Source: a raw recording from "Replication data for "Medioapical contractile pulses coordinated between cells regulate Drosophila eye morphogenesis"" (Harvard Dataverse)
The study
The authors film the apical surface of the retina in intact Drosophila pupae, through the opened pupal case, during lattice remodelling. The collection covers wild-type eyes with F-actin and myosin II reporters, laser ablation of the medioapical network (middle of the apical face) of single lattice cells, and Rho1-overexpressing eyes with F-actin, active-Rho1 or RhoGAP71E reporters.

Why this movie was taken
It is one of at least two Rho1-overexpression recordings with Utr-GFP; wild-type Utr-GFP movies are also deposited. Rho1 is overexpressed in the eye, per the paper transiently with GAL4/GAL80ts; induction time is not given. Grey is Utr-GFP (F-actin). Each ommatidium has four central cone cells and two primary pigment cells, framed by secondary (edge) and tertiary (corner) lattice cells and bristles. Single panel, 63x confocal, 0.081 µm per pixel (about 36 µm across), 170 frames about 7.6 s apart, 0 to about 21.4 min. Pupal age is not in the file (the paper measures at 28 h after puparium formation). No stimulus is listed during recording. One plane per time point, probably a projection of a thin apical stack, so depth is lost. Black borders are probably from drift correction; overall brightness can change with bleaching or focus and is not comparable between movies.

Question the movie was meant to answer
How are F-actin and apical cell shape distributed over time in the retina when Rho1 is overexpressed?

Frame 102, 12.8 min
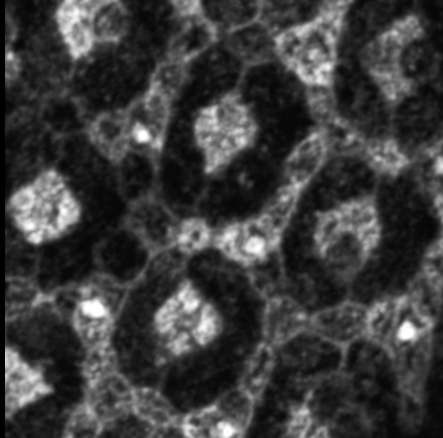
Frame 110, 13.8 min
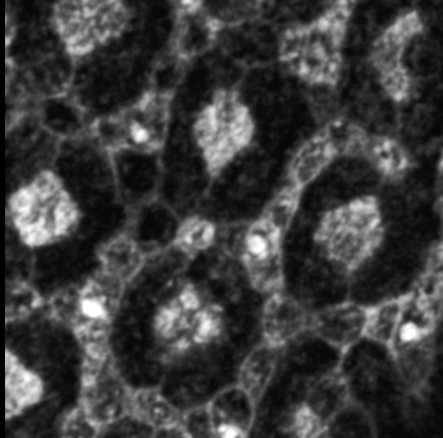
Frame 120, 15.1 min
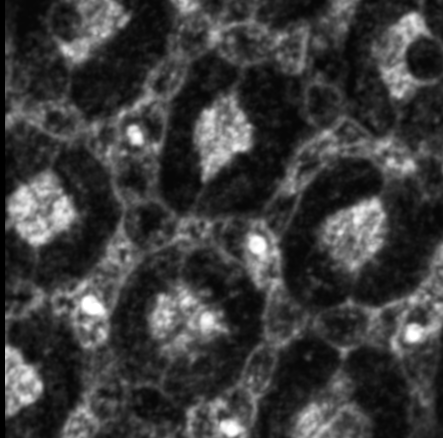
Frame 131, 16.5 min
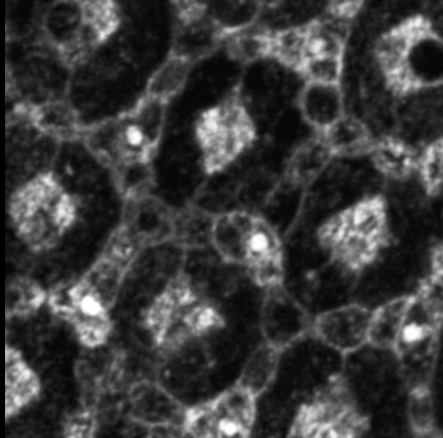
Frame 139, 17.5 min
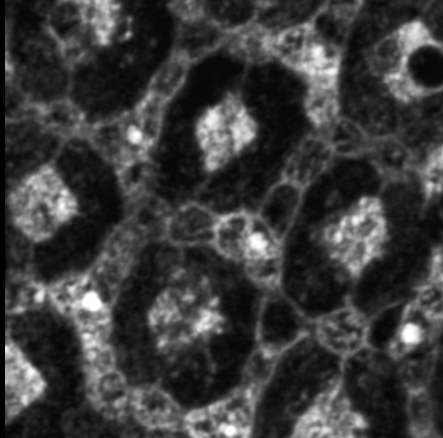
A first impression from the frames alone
One cone cell's cleared apex becomes a sharply round, uniformly black disc that does not refill. Frames: the cell pales at about 12.5 min, is a round dark patch by 14.6 min and a smooth black disc about 3.3 µm across by 16.5-17 min. It stays so to the end, while an adjacent cone cell in the same cluster clears and refills (about 17.5-20.6 min). Other cleared cone cells stay smaller, keep speckle and refill within minutes. A cone cell at about this place was also clear from 0 to about 4.6 min and then recovered. Inference: a reversible relaxed state may have passed a threshold into a vacuole, blister or apical swelling that excludes cytosol and probe. Alternatives are an extremely relaxed dome whose cap lies outside the imaged depth, or early damage or extrusion. A persistent outcome of a normally reversible pulse would be a new failure mode of Rho1 excess or of imaging.

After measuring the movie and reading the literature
One eye cell's surface turns into black disc
In one fly eye making extra Rho1, one cone cell out of about 48 examined in two such eyes became a smooth, round, actin-poor disc that was still there when filming stopped; why it did so is unknown.

First, what cannot be tested here. The deposit has one projected plane, no membrane, cytosolic or lumen marker, and ends with the disc present. So it cannot separate an apex that has moved out of the imaged depth from a fluid-filled vacuole, nor say whether the cell recovers.

Cone cells are the four cells at the centre of each fly ommatidium. In the two Rho1-overexpressing eyes their actin-rich outer faces repeatedly clear and refill. One cell, at the right edge of the first eye, does so in an extreme way. It is cleared at the start, refills, and becomes the brightest cone cell in its cluster. From about frame 90 the mesh breaks into speckles within a round outline and fades. Intensity falls from 48 at frame 97 to 5 at frame 133 and stays at 4-6, while the frame mean is flat. The disc is 3.55 um wide, fits a circle to 0.06 um, and covers about 10 um2, against 22-26 um2 for whole four-cell clusters. An adjacent cone cell clears and refills meanwhile.

It is an outlier: 1 of 5 clusters here, 0 of 7 in the other Rho1 eye and 0 of 23 in wild type hold a deep hole for over a minute. The disc lasts 6.7-7.9 min and is cut off by the end; the next longest run at contrast >0.5 is 1.7 min, in wild type. One event in 12 Rho1 clusters against none in 23 is no evidence for a Rho1 effect.

My leading reading (0.45) is a deep, prolonged relaxed phase with a rounded, probably domed apex. It begins like other clearings, and this cell had recovered once. Against it, the disc is 3-5 times darker than other cleared cone cells and clearly darker than its own ommatidium's pigment cells, which read 11.5-27 with speckle. Only one pigment cell next door is as dark. That keeps a vacuole or inverse bleb open (0.3). Damage is possible (0.13).

Projection, drift correction and smoothing could not draw such a sharp disc that grows inside one cell's outline in consecutive frames, but projection could make a displaced cap look like an absence.

The nearest paper I opened models inverse blebs in endothelium (PMC9944300). What remains unreported in what I could read is one persistent actin-poor cone-cell apex. The source paper could not be read.

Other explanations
1. Fluid-filled vacuole, inverse bleb or blister displacing cytosol (about 0.3, raised after). For: near-perfect circle, thin bright rim, uniform floor intensity, darker than its own ommatidium's pigment cells. Against: it fills in from a whole cleared apex by gradual loss of speckle, not by visible growth of a small cavity; one neighbouring pigment cell is equally dark. Needs a lumen or membrane marker.
2. Cell damage, early extrusion or cell loss (about 0.13). For: local, no refill seen, light dose unknown. Against: no shrinkage, no neighbours closing in, adjacent cone cell recovers. Needs a viability marker or longer film.
3. Overlying droplet or debris (about 0.05). Against: it emerges within the cell's existing outline and neighbouring junctions are not hidden.
4. Processing, focus, border or projection alone (about 0.07). Against: flat frame mean, no duplicated frames, single larger frame jump at frame 77, before the event, right black border gone by frame 41, disc visible in single frames. For: one projected plane cannot separate an absent cap from a displaced cap, and the disc lies at the field edge.

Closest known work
Nearest opened: PMC9944300 (passages), a model of inverse blebs / giant vacuoles in endothelial cells. Same: local cortex weakening, spherical outline, actin shell, minutes scale. Different: endothelium, imposed pressure, known invagination. Left as new: a persistent round actin-poor apex in one Drosophila cone cell.
PMC5443664 (passages): actomyosin tension shapes fly cone cells, image at 41 h. Same cell type; no medioapical clearing or disc in the passages read.
Abstracts only: PMC7603353 (Marcksl1 excess, apical blebbing in endothelium); PMC3174941 (DRhoGEF2 excess lengthens contraction in amnioserosa); PMC4168998 (actin in retinal lumen).

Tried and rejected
Bleaching, global focus and duplicated frames: rejected. My own earlier statement that the disc is no darker than pigment-cell cytosol was too broad: true of one neighbouring-ommatidium cell, false for its own ommatidium. In a check the sample at (362,60) labelled pigment cell was on a cone-cell area, so a check replaces it. Darkest-patch search finds pigment cells or empty field, so it was replaced. Automatic clusters in a check included bristle groups and missed clusters, so a check used hand-placed centres. Fixed-position traces lost the disc after frame 132. A visible transient hole in the other Rho1 eye scores only 0.48-0.58, so thresholds of 0.5 and above miss shallow clearings: those counts concern deep discs only. Brightness floors differ between movies, so genotype comparison is qualitative.

